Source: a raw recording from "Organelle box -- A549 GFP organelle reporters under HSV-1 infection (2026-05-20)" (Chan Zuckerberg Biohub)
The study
Live A549 human lung adenocarcinoma cells, each well carrying one GFP-tagged organelle marker, were left uninfected or given mCherry-tagged herpes simplex virus 1 (HSV-1) at MOI 3 and imaged every 3 h on a spinning-disk confocal.

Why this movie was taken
It is one field of infected well C2 in a collection comparing organelle reporters with and without virus; the other movies listed show more fields of this well and of uninfected well D2. It was not chosen for what it shows. Top left: GFP-tagged MAP4, a microtubule marker (maximum projection, which may not span the cells' whole depth). Top right: label-free phase, one plane. Bottom left: viral mCherry, which fills infected cells, one plane. Bottom right: Hoechst (DNA), one plane. There are 8 frames, at 0, 3, 6, 9, 12, 15, 18 and 21 h after virus was added; 0.349 µm per pixel. Contrast is fixed, with gamma 0.7 for fluorescence, and the brightest parts can saturate. Bleaching, drift and focus are uncorrected. Cells can move, divide or detach unseen between frames, and fields of one well may overlap and are not independent replicates.

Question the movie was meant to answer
Do the microtubule reporter, cell shape, viral mCherry and DNA stain change over 21 h after virus is added, and if so when and in which cells?

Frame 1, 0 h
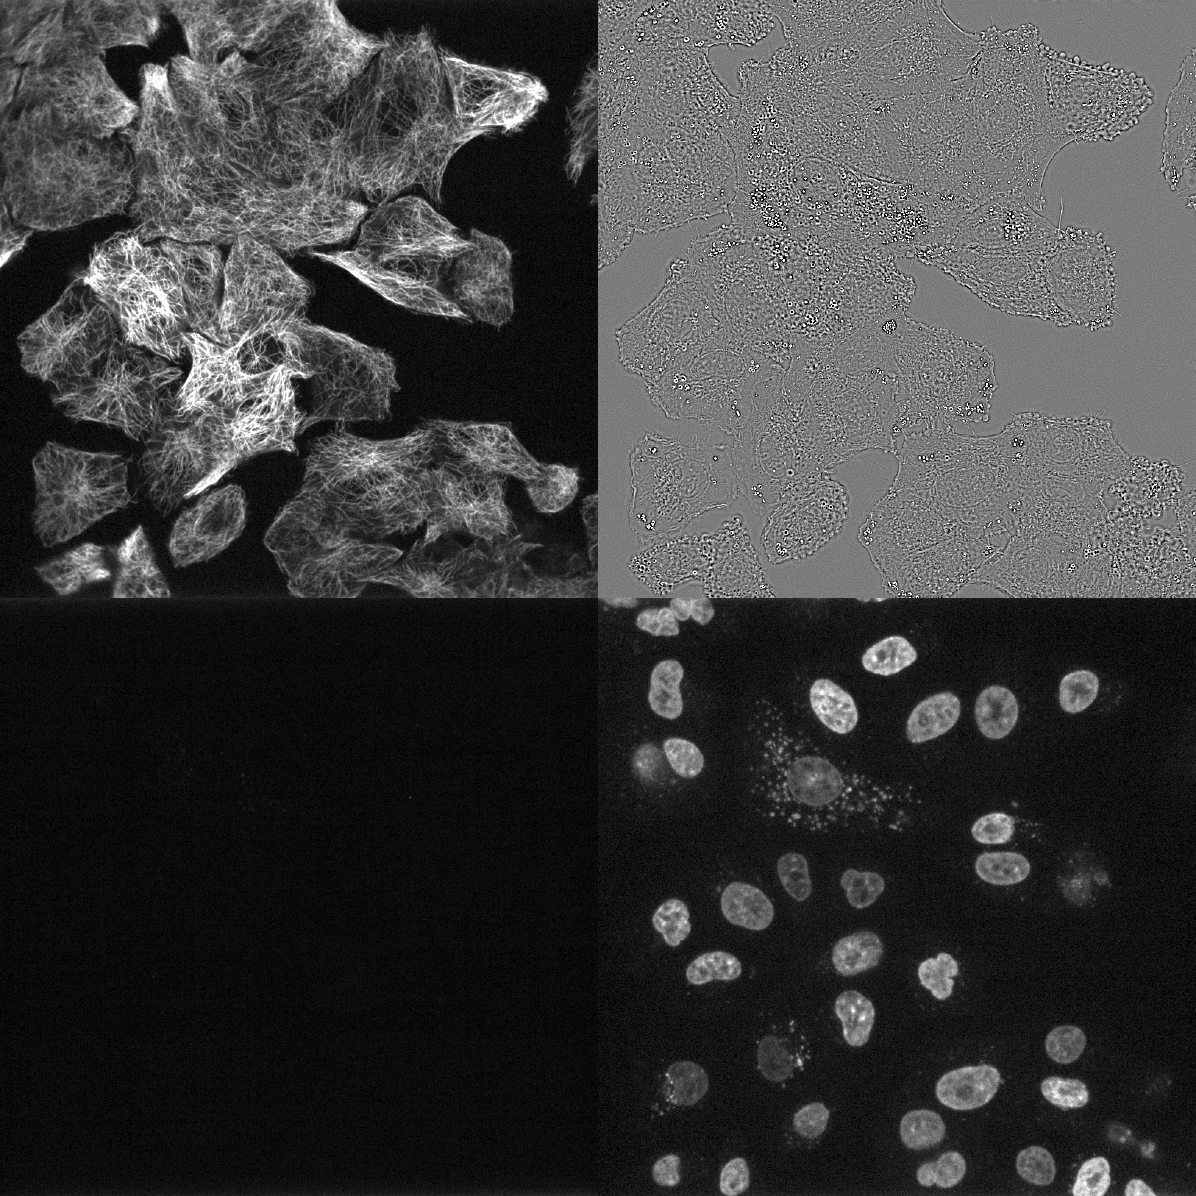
These A549 cells are epithelial, and their microtubules support cell shape and serve as tracks for dynein and kinesin. GFP-MAP4 binds along the microtubule lattice, so it reports where polymer lies, though extra MAP4 can itself stabilise and bundle microtubules. From other work, HSV-1 capsids ride dynein toward the nucleus and release their DNA through nuclear pores; viral genes are then expressed and genomes replicated there, while host chromatin is displaced. mCherry should reveal which cells reach viral gene expression, and the other channels what happens to their microtubules, chromatin and adhesion. At MOI 3, Poisson statistics predict that about 95% of cells receive an infectious particle, but not that they progress together.

At 0 h the cells look uninfected: mCherry is essentially at background, as expected before viral protein is made, so entry cannot be judged. The cells are spread in flat islands with intact filament networks, some radiating from a focus near the nucleus, probably the centrosome, others criss-crossing. Brighter, thicker-looking bundles in a few cells probably reflect higher reporter expression. Nuclei are in interphase, oval or lobed, with textured chromatin. A few dim nuclei are surrounded by Hoechst-positive puncta, in the largest case among phase-visible granules, possibly dye held in acidic vesicles; this variation precedes any viral effect.

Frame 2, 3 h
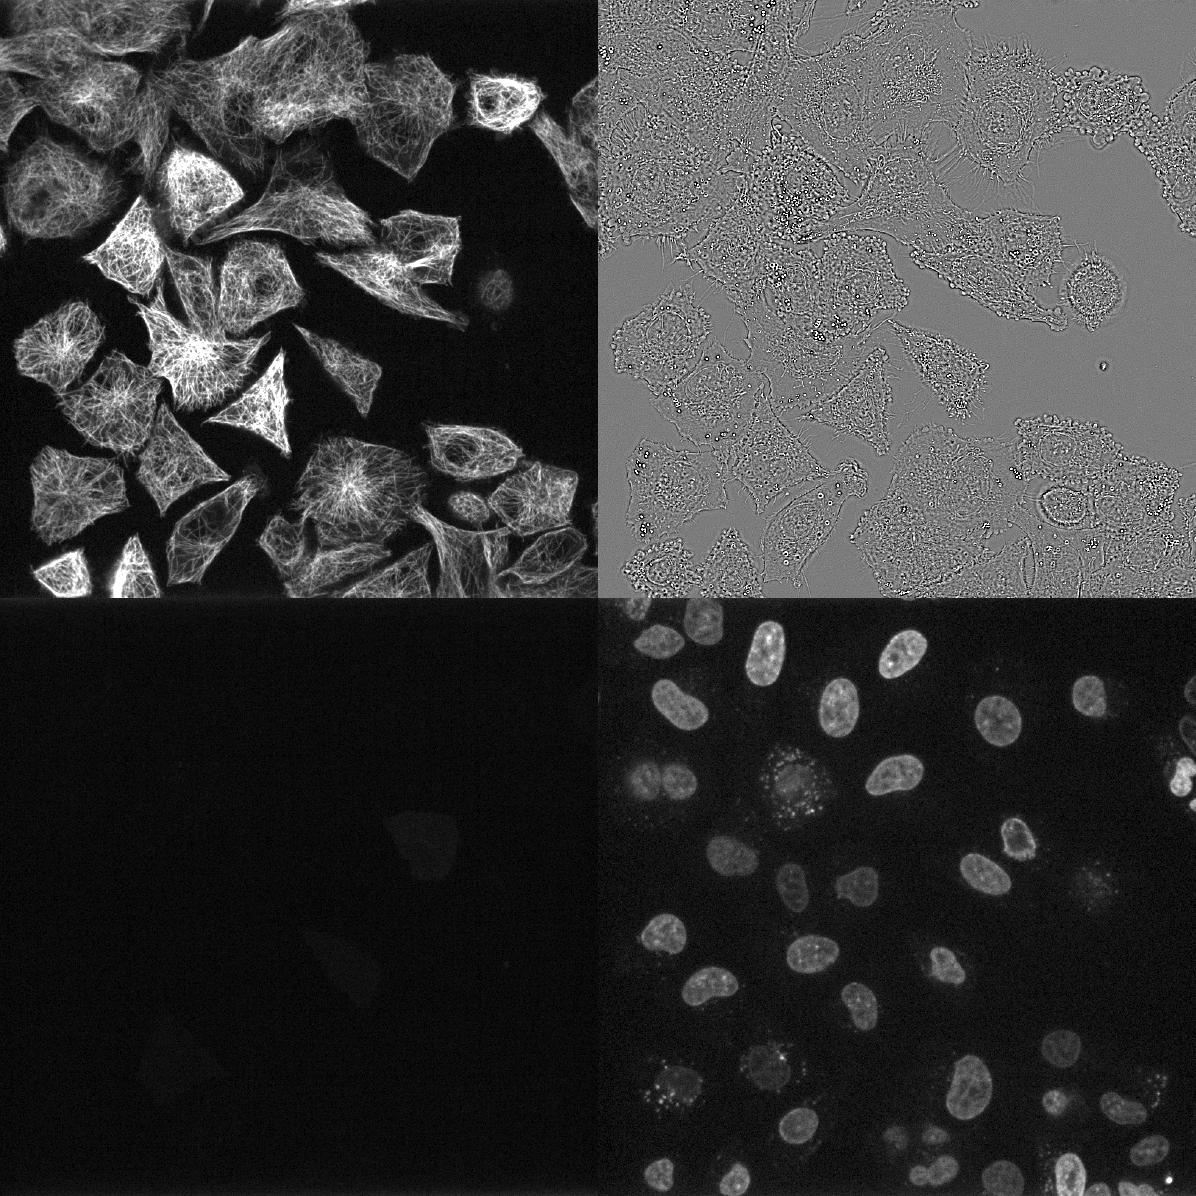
The cells are pulling in and loosening from their neighbours as the first of them begin viral expression. The central island has broken into separate angular or triangular cells, whereas the upper sheet is shrinking but still largely joined; GFP-MAP4-covered area falls from about 73% to 64% of the field. Fine fibres at several margins in phase are probably retraction fibres held by remaining adhesions. Actomyosin contraction against weakened junctions could explain this. Most retracting cells lack detectable mCherry, yet uninfected fields stay as sheets over these hours, so handling alone is unlikely; infection below detection or a response to the inoculum remain possible.

mCherry is just above background in three cells, and marginally in a fourth at the field's edge, consistent with early viral gene expression and uneven timing. The brightest, in the pair at the island's right edge, has a nucleus with a brighter Hoechst rim, as does a nucleus at the field's edge, possibly early chromatin displacement, though most nuclei look ordinary.

Microtubules remain filamentous, several arrays radiating clearly from a centre, so the cells change shape without losing polymer. Brighter GFP-MAP4 in compact cells probably reflects filaments packed into less area. The dim cell beside that pair has rounded up without visible mCherry or condensed chromosomes, arguing for detachment or stress over mitosis.

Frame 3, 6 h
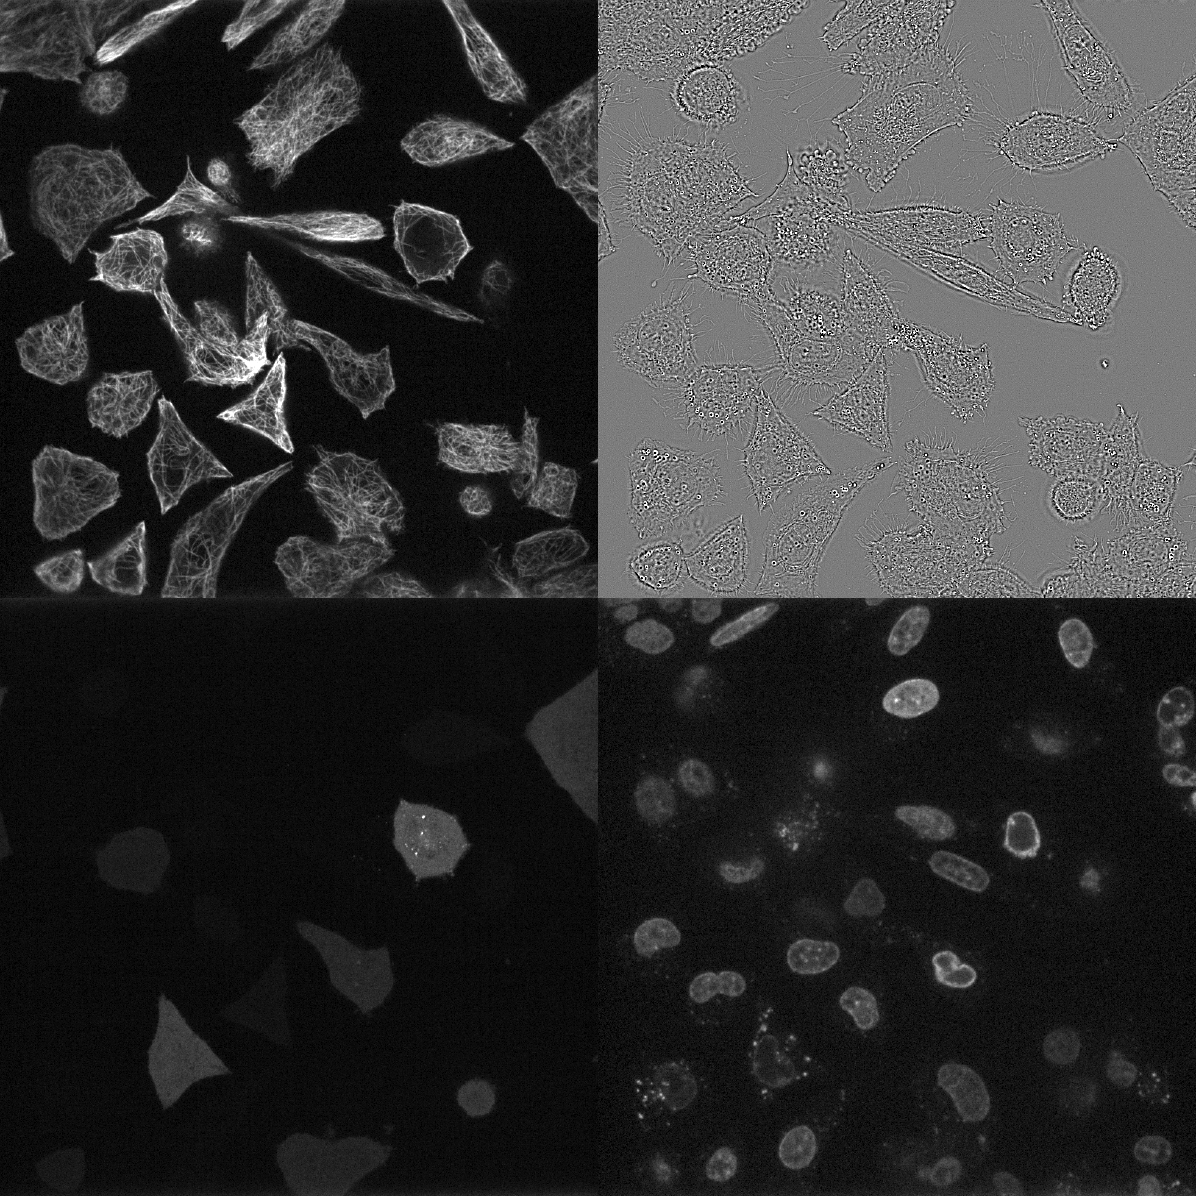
Viral gene expression is now well under way in a subset of cells, and the most advanced one is reorganising its nucleus and microtubules together. The three cells that led at 3 h have brightened and several more have joined them, so mCherry still reports staggered progress. The brightest, in the former pair at the island's right edge, has a Hoechst rim around a dark nuclear interior, strengthening the earlier suggestion of displaced chromatin; expanding viral replication compartments are the probable cause, as they push host chromatin outward in other HSV-1 infections [PMC6832731]. The teardrop-shaped leader beside the central cluster shows a similar rim, whereas the angular leader below it, now brighter in mCherry than the teardrop, has a dim nucleus with only a faint edge. mCherry puncta in the brightest cell could be aggregates or vesicles.

That cell's dense microtubule array has become a peripheral band around a sparse centre. Weaker centrosomal anchoring or loss of central polymer could each explain this; in other HSV-1-infected cells the viral protein ICP0 can dismantle microtubules [PMC2882321]. Other leaders keep more filaments inside.

Retraction continues and peaks in this interval, covered area falling to about 47% of the field. The upper island has split and some cells with little or no mCherry have become spindles, so shape change does not track reporter level. The dim round cell remains undivided, further weakening mitosis; a faint diffuse signal just above background, no stronger than the weakest leader's at 3 h, could be weak expression, autofluorescence or blur.

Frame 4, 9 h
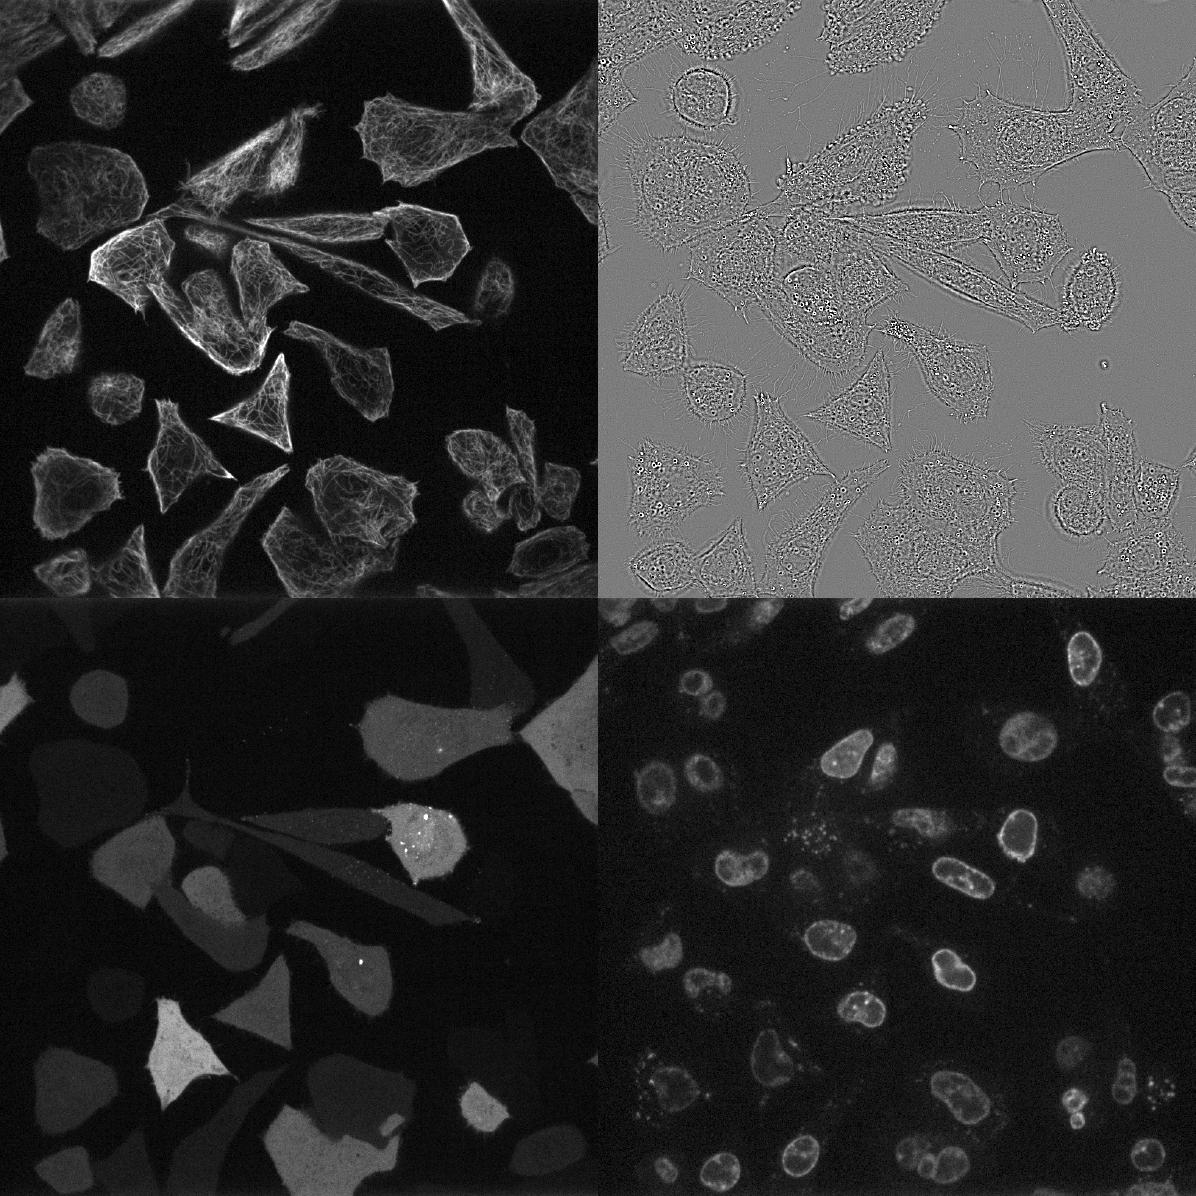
Viral gene expression has spread from a minority to most cells, while microtubules are being rearranged rather than dismantled. Nearly every cell that showed mCherry at 6 h is brighter, and the angular cell below the central cluster now exceeds the original leader. The spindles joined later, so their earlier elongation could have accompanied infection below detection, although the other explanations remain. More nuclei show Hoechst rims with darker interiors or coarse clumps, consistent with replication compartments displacing chromatin, though focus varies in this single plane.

The original leader keeps a peripheral microtubule band, but thin, curved filaments now cross its formerly sparse centre. This weakens lasting loss of central polymer and favours reorganisation, probably with less centrosomal control. Curved, non-radial filaments also appear in several other infected cells.

Retraction is not one-way: the compact cell at upper right has spread broadly while gaining mCherry, so its adhesion and cytoskeleton still work, and covered area across the field has stopped falling. The dim round cell's diffuse signal is no stronger than at 6 h while its neighbours climb, so expression has either stalled there or never begun; its filaments show that it still retains polymer.

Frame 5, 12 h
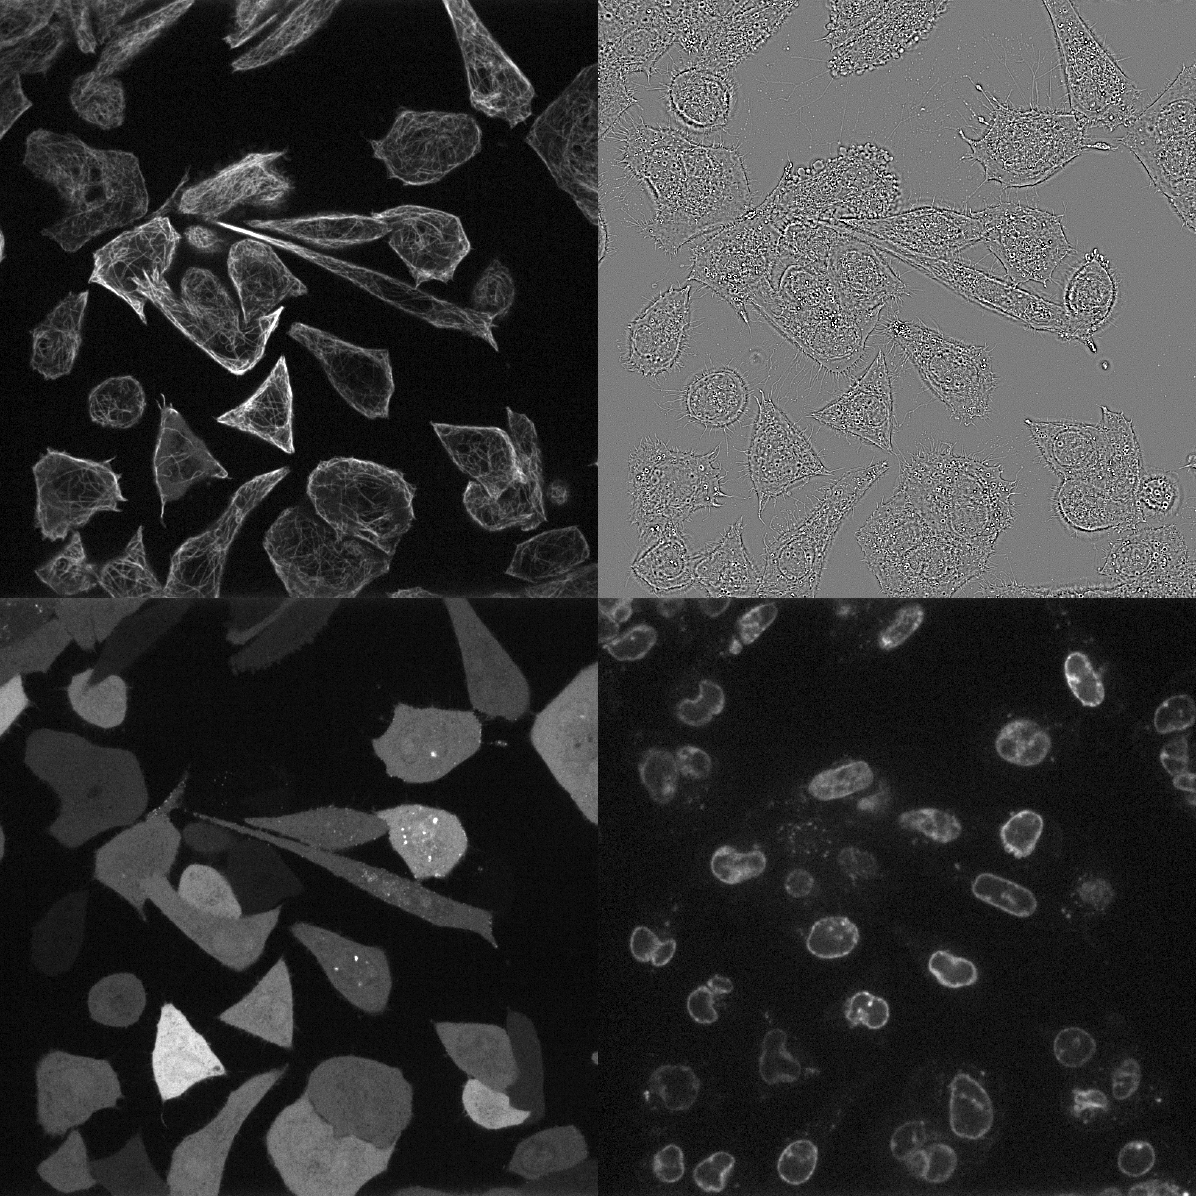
Viral expression is now nearly field-wide, and the brightest cell is the first to show its microtubule reporter losing filamentous order. In that angular cell below the central cluster, GFP-MAP4 has become a smooth haze with only a few filaments, while its concave sides and pointed corner have pulled in. Microtubule loss or MAP4 release from the lattice could each explain this; mCherry bleed-through probably adds little, since the GFP background is nearly flat across other cells with very different mCherry. In other HSV-1-infected cells ICP0 can dismantle microtubules [PMC2882321], though nothing here reports it. The original leader has gained little mCherry and keeps its filaments, so disassembly is not general and could depend on viral load or stage.

Late starters are catching up: both mCherry-positive spindles are brighter, and the longer one's nucleus now has a sharper Hoechst rim around a dark interior, as expected if replication compartments are expanding.

The broadly spread upper-right cell has withdrawn its tail, leaving a thin strand and an mCherry-positive fragment, so its spreading was temporary. Contraction also continues where mCherry is barely detectable or absent: the cell above the central cluster has shortened with rounder blebs, and a small one at lower right has rounded up without detectable mCherry, so stress apart from infection remains possible.

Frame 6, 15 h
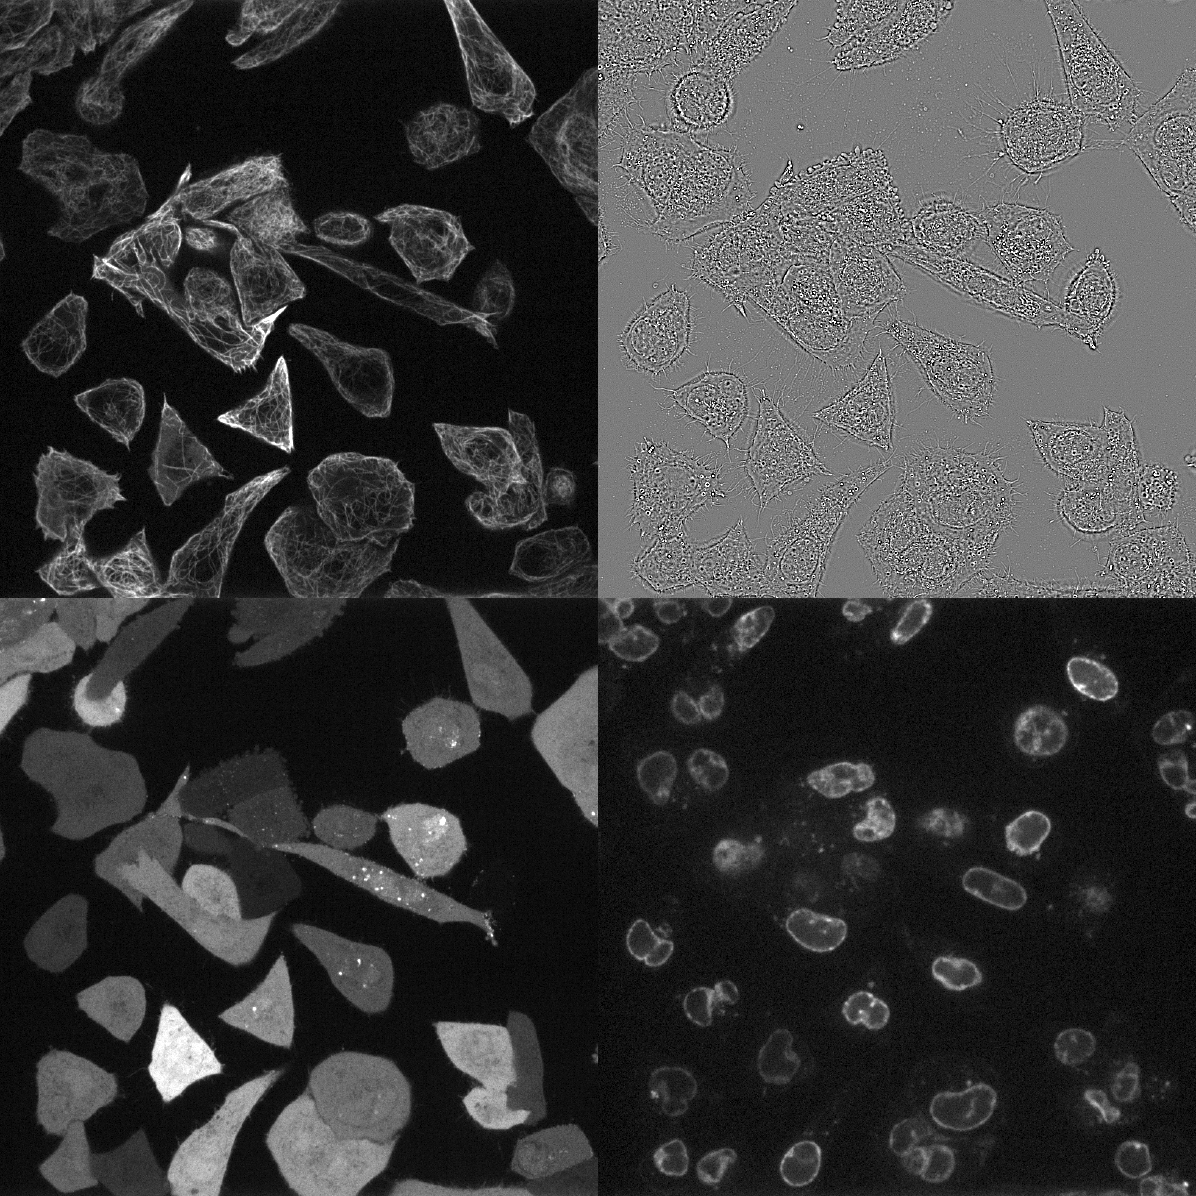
Infected cells are still remodelling adhesion and microtubules, in both directions. The upper-right cell has drawn in to a compact form ringed by fine fibres, probably retraction fibres, while the shorter spindle has collapsed to an oval. The longer spindle's tail has thinned and its opposite tip is fragmenting; a few mCherry particles now sit at the edge of the dim cell it touches, so shed material may be reaching that cell. Meanwhile the round cell at left has re-spread as its mCherry rises, and the blebbed cell above the central cluster has flattened beside a newly spread neighbour, probably a previously compact cell. Both now show faint mCherry, so infection below detection could have contributed to the earlier blebbing.

mCherry puncta have grown in the longer spindle and cluster near the nucleus in the upper-right cell and original leader. Aggregates or dynein-gathered vesicles are possible.

The angular, brightest cell has not recovered its microtubule order: a few straight GFP-MAP4 filaments cross a haze as strong as at 12 h. Its broad neighbour at lower left is becoming hazier too, although its mCherry is only about a third as bright, so viral load alone does not set the timing. Elsewhere, curved networks and edge bundles persist, and many nuclei keep Hoechst rims.

